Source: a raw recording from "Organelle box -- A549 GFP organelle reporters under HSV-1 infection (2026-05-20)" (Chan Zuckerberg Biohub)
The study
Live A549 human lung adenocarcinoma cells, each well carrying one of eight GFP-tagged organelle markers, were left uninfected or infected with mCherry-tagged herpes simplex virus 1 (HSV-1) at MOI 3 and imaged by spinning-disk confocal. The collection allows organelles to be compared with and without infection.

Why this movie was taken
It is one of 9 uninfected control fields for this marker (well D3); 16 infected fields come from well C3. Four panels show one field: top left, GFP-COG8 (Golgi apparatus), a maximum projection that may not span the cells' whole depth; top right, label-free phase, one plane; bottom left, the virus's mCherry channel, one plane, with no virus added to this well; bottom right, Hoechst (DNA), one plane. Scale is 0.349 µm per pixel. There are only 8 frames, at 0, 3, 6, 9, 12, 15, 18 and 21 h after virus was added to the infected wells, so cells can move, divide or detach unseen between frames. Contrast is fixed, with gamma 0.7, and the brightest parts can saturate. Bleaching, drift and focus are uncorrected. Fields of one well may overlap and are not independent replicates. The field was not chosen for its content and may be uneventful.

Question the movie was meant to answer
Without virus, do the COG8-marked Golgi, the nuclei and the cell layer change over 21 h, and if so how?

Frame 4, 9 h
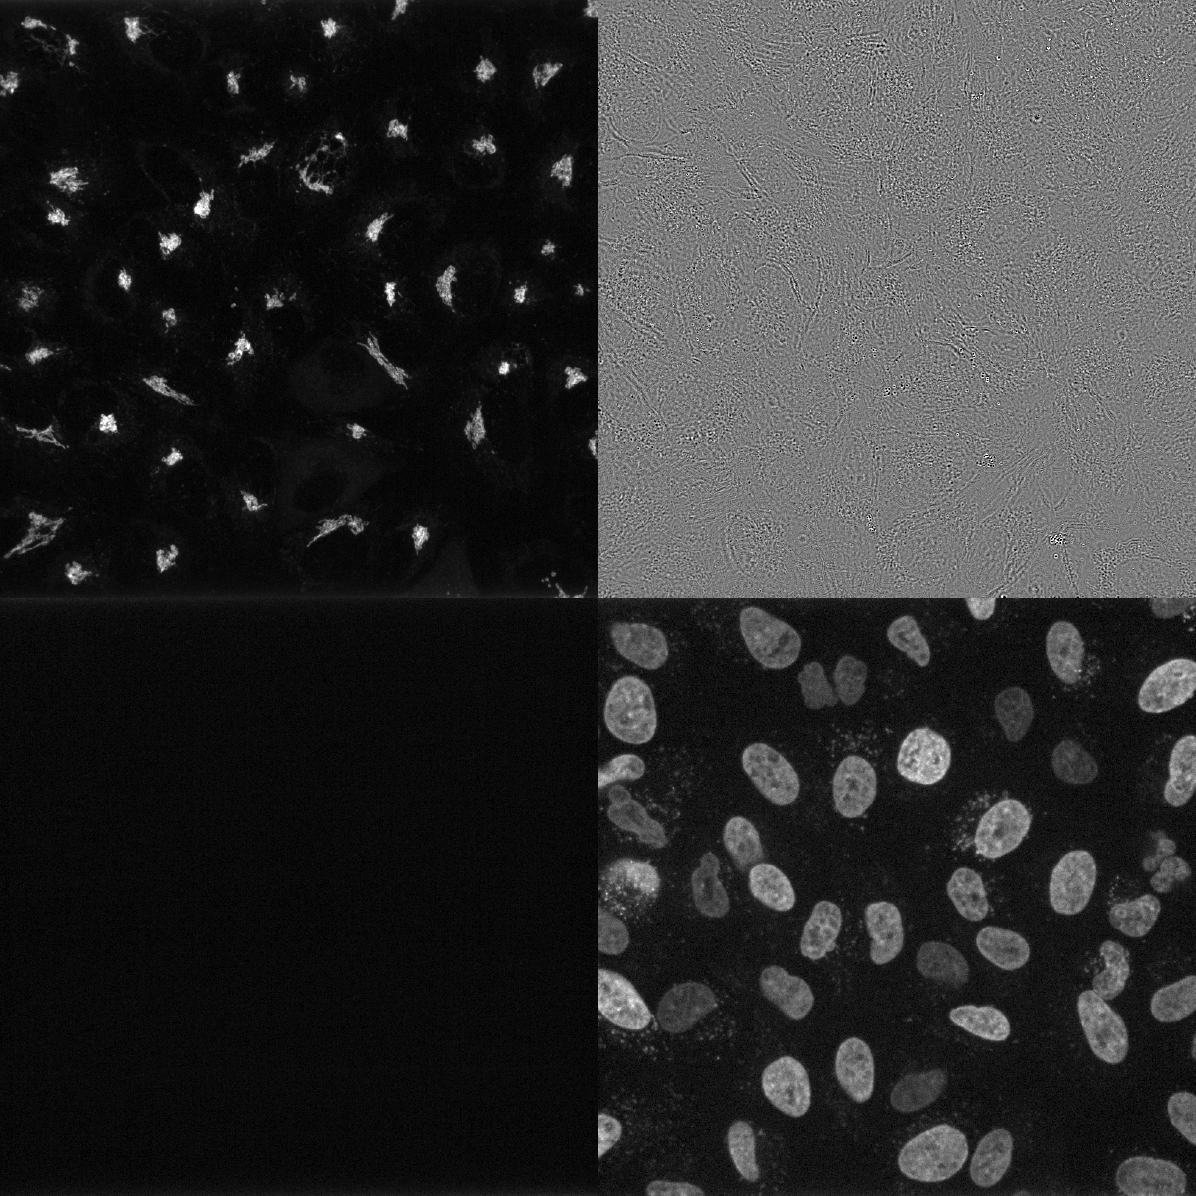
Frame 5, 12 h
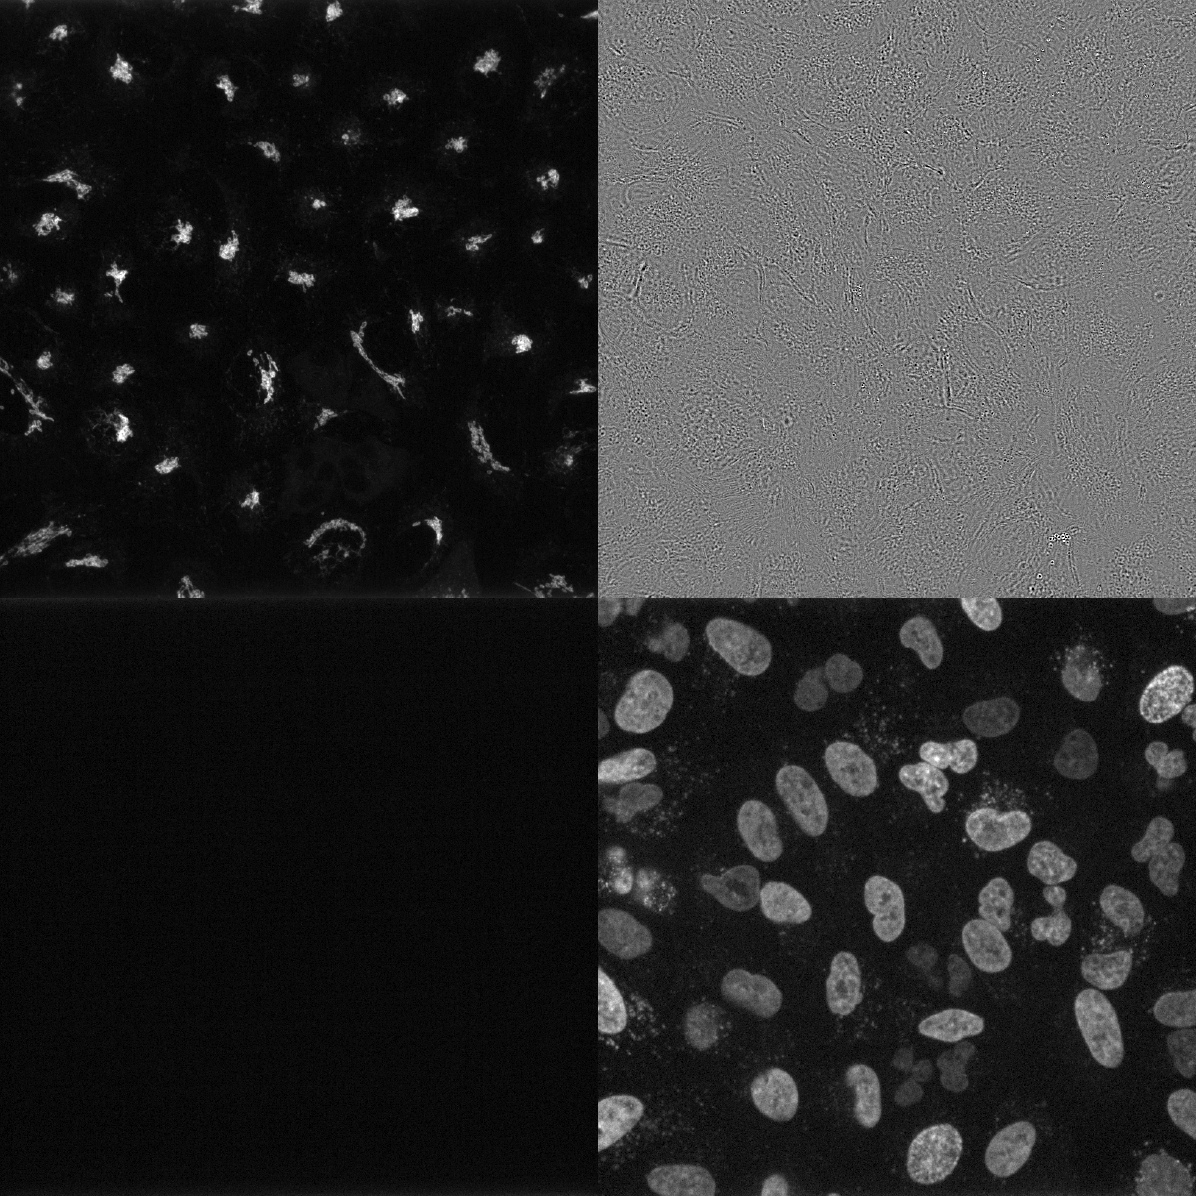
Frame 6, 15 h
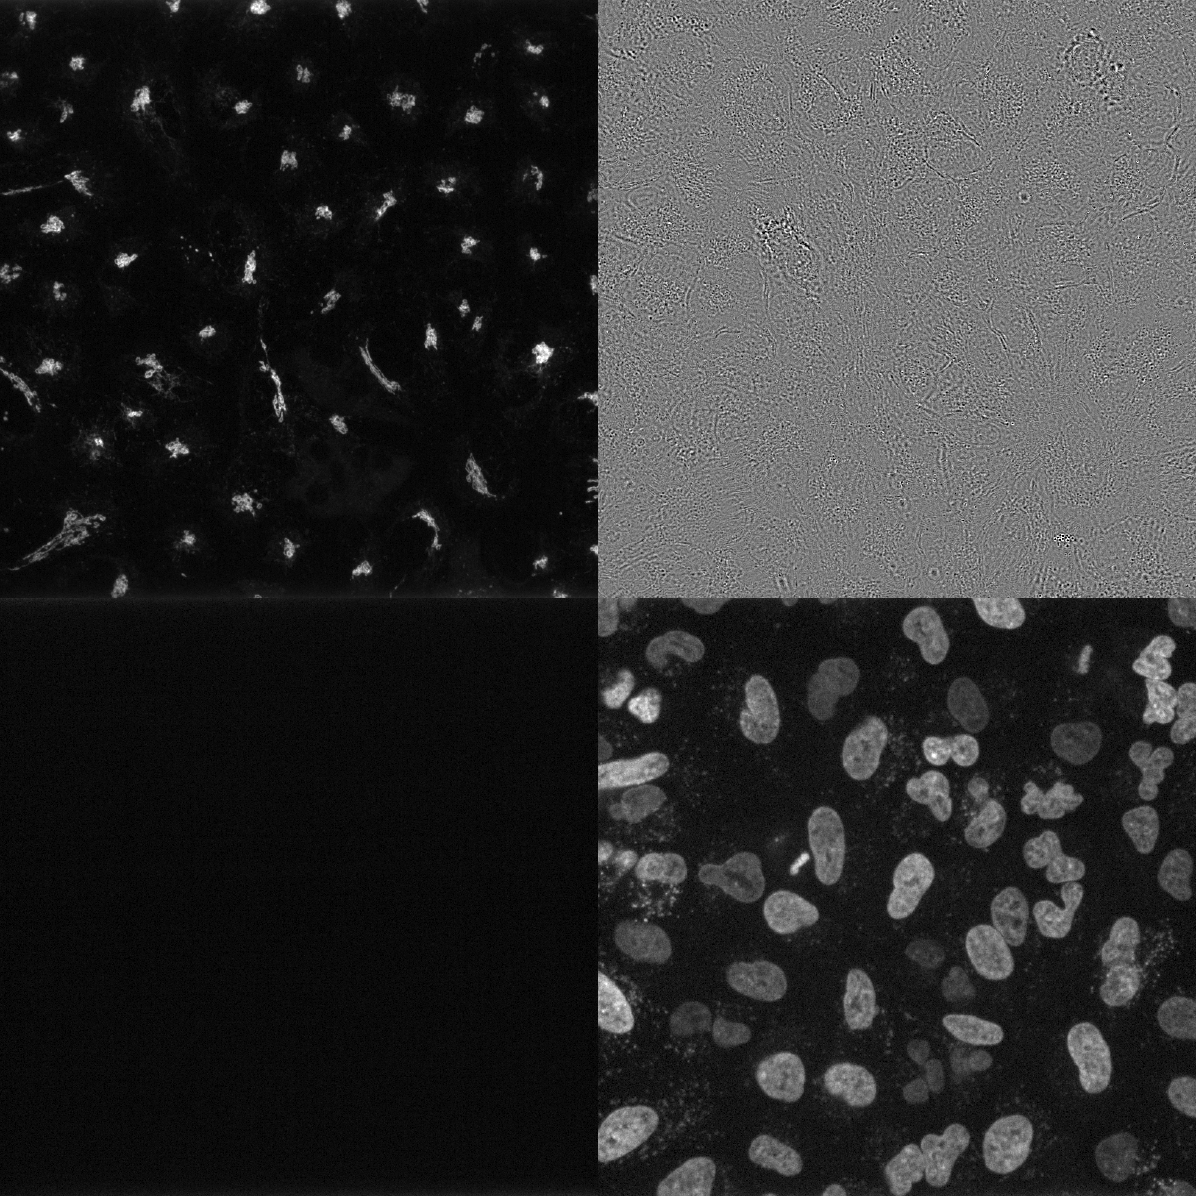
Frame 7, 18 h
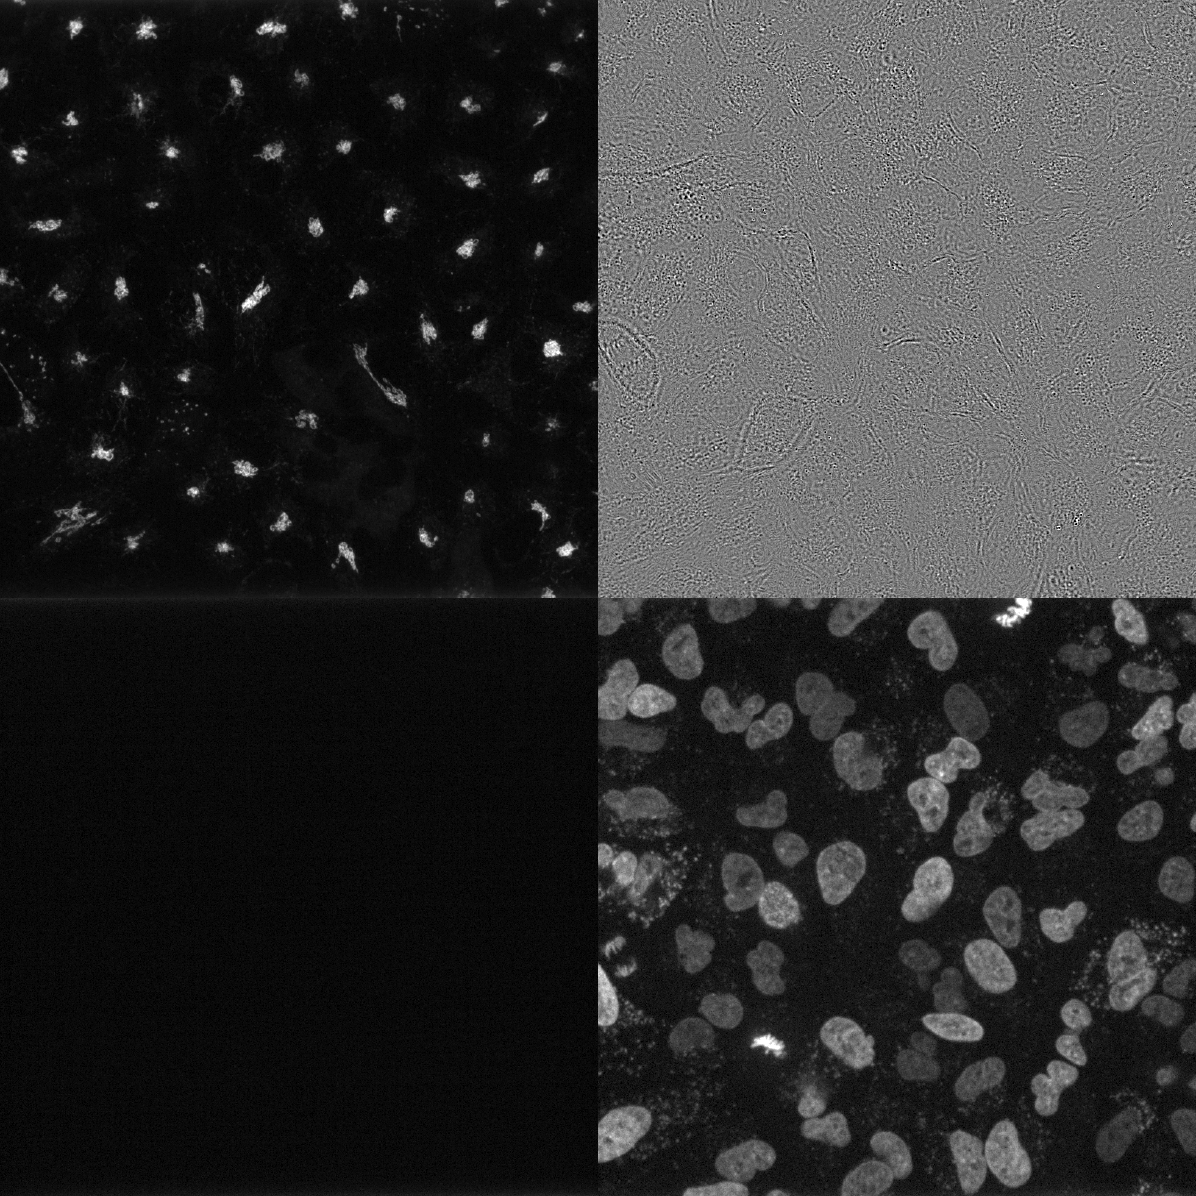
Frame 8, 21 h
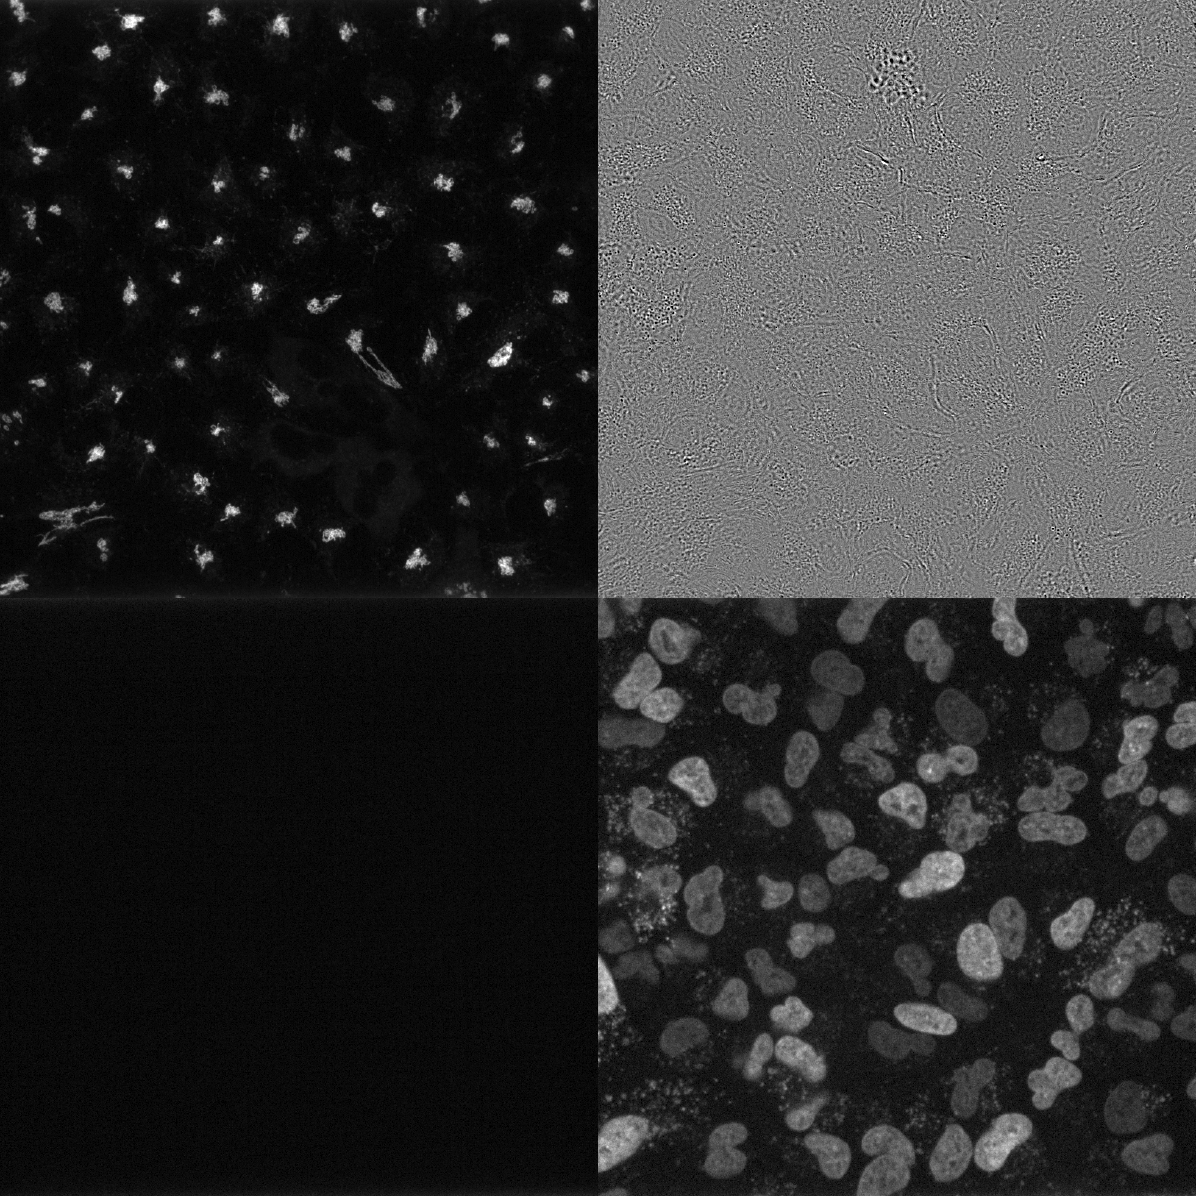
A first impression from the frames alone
Nuclear lobing seems tied to passing through mitosis late in the movie; nuclei that do not divide stay smooth. Seen: the bright, round 9 h nucleus gives two strongly lobed nuclei at 12 h. Both are still lobed at 15 and 18 h, and at least one is still dumbbell-shaped at 21 h. The best-followed daughter from a 0-3 h division was smooth by 6 h. Two probable non-dividers, a smooth oval right of centre and a spindle-shaped nucleus near the hazy cells, keep even outlines to 21 h despite the same dye, light and crowding. Inference: crowding or direct interphase damage alone does not explain the lobing. A better fit is faulty or slow nuclear reassembly that worsens with cumulative Hoechst and light, for example through chromosome mis-segregation. Known: fluorescence imaging of Hoechst-labelled DNA can disturb mitosis. Because this is an uninfected control, such lobing could be mistaken for a viral nuclear effect. Identities across 3 h gaps are uncertain.

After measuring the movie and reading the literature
Late-born nuclei often stay lobed; cause untested
In uninfected lung cancer cells from one well, 11 of 19 followed nuclei born after 6 hours were still lobed about 3 hours after being first seen, against 0 of 10 born earlier, while 11 hand-picked undivided nuclei stayed smooth; crowding could explain the difference as well as imaging damage.

The test that matters most was not run: no undivided nuclei were sampled blindly, and my 11 non-dividers were picked by eye. A second test went against the proposed cause: where crowding overlaps, late and early daughters are equally smooth (5 v 10). The claims below are limited accordingly.

Uninfected A549 nuclei become more lobed over 21 h. The named pair is real: a bright, round nucleus at 9 h gives two lobed nuclei at 12 h. One stays a dumbbell to 21 h; its sister recovers by 18 h.

In the main field and two further fields of this well, newborn nuclei are often folded. Three hours after first being seen, 0 of 10 born by 6 h were lobed, against 11 of 19 born later. The difference holds when divisions are counted (6 v 10), when main is left out (4 v 7) and at three thresholds. The eleven chosen non-dividers stayed smooth. Less open to selection, 9 of 10 early daughters remained smooth while followed; the tenth was indented at 18 h. One nucleus in D_3_4 was smooth for 18 h, then replaced by two lobed daughters.

Several findings cut the other way. Eight of 19 late daughters were not lobed, and D_3_5 shows the effect only weakly. At first sight early and late daughters do not differ significantly (p=0.30). N4 was indented while apparently undivided, some nuclei were lobed at 0 h, and a touching pair in D_3_4, lobed at 6 h, could not be assigned and was not scored. So division is probably the main entry to lobing in these cells, but not the only possible one.

Poor recovery has no established cause. Light and dye damage is plausible: one late anaphase shows lagging chromatin and one telophase a bridge, but other late ones look clean. Later daughters are also born into denser surroundings (coverage 0.26 v 0.18), so crowding is as good an explanation.

Hoechst is one plane, not a projection or average. A slice through a tall or tilted newborn nucleus could look lobed, especially in a crowded layer; one plane cannot exclude this. Three-hour sampling hides divisions. Gamma and size reduction do not differ between neighbours in a frame.

The record has no paper and gives no dose. The nearest work opened, PMC6548778, shows oxidant misshaping nuclei through mitosis. What may be new is only the birth-time dependence in one imaged well. Unimaged and Hoechst-free wells at matched density, scored blind, would decide.

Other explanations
1. Crowding at birth limits smoothing (about 0.4). For: surrounding nuclear coverage 0.18 early v 0.26 late; no difference where coverage overlaps (10 v 5). Against: among late births coverage is not significantly linked to solidity (rho -0.41, p=0.09; -0.29 and -0.08 at other thresholds); areas are similar (1475 v 1522 px). Coverage and time are confounded. Smooth non-dividers do not refute it, because they spread before the layer filled.
2. Ordinary early-G1 shape plus A549 background, with slow recovery not yet complete (about 0.15). For: lobed nuclei at 0 h; L1 0.86 at 0 h to 0.96 at 6 h; first-sight difference not significant. Against: age-matched difference 3 h later.
3. Undivided nuclei lobe too, missed by my selection (about 0.2 as a substantial contributor; can coexist with 1 or 2). For: N4, E1 and the unscored D_3_4 pair. Against: 9 of 10 early daughters stay smooth afterwards.
4. Measurement artefact for the main difference (about 0.05): see the slice caveat in the report.

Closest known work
Nearest opened: PMC6548778. H2O2 misshapes nuclei chiefly in mitotic cells, by hindering PP2A/BAF-dependent envelope reassembly (HeLa). Same: division as entry. Differs: added oxidant, no imaging run. Left as new: only the possible dependence of recovery on birth time in a Hoechst run imaged every 3 h, cause unknown.
PMC10509460 (opened in passages): SiR-Hoechst plus light gives dose-, time- and light-dependent segregation errors and bridges. Differs: another dye; daughter lobing not found in passages read.
PMC10620154 (opened in passages): blue light prolongs mitosis; no match for Hoechst, 'nuclear shape' or 'lobed'.
PMC12738901 (opened in passages): near-UV delays division; daughter nuclear shape not found.
PMC11468280 (opened in passages): Hoechst >=57 nM slows proliferation; no lobing in passages read.
PMC13761373 (opened in passages): mouse fibroblast blebs typically form within 12 h after mitosis; blebs, not whole-nucleus lobes.
PMC10308086 (opened in passages): excess lamina folds smooth as cells spread; supports the crowding rival.
PMC2851613 (abstract only): micronuclei and some buds arise from bridges under replication stress.

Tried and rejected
Whole-field solidity as proof: touching nuclei and cytoplasmic dots lower it; a larger opening reduced the dots. D_3_3 as a replicate: overlaps main, though three non-dividers come from its area. Wrongly merged or split objects (Q1/Q2 at 15 h, P1 and U2 at 18 h, c1 at 18-21 h) were excluded from the final comparison (10 v 18); the 11-of-19 count in a check still includes P1 at 18 h, scored not lobed from a bad outline. Small area as proof of recent birth at 21 h: lobed nuclei are smaller in D_3_5 and D_3_4, but not in main. Infected wells: confounded. Not run: blind scoring and unselected tracking of undivided nuclei.

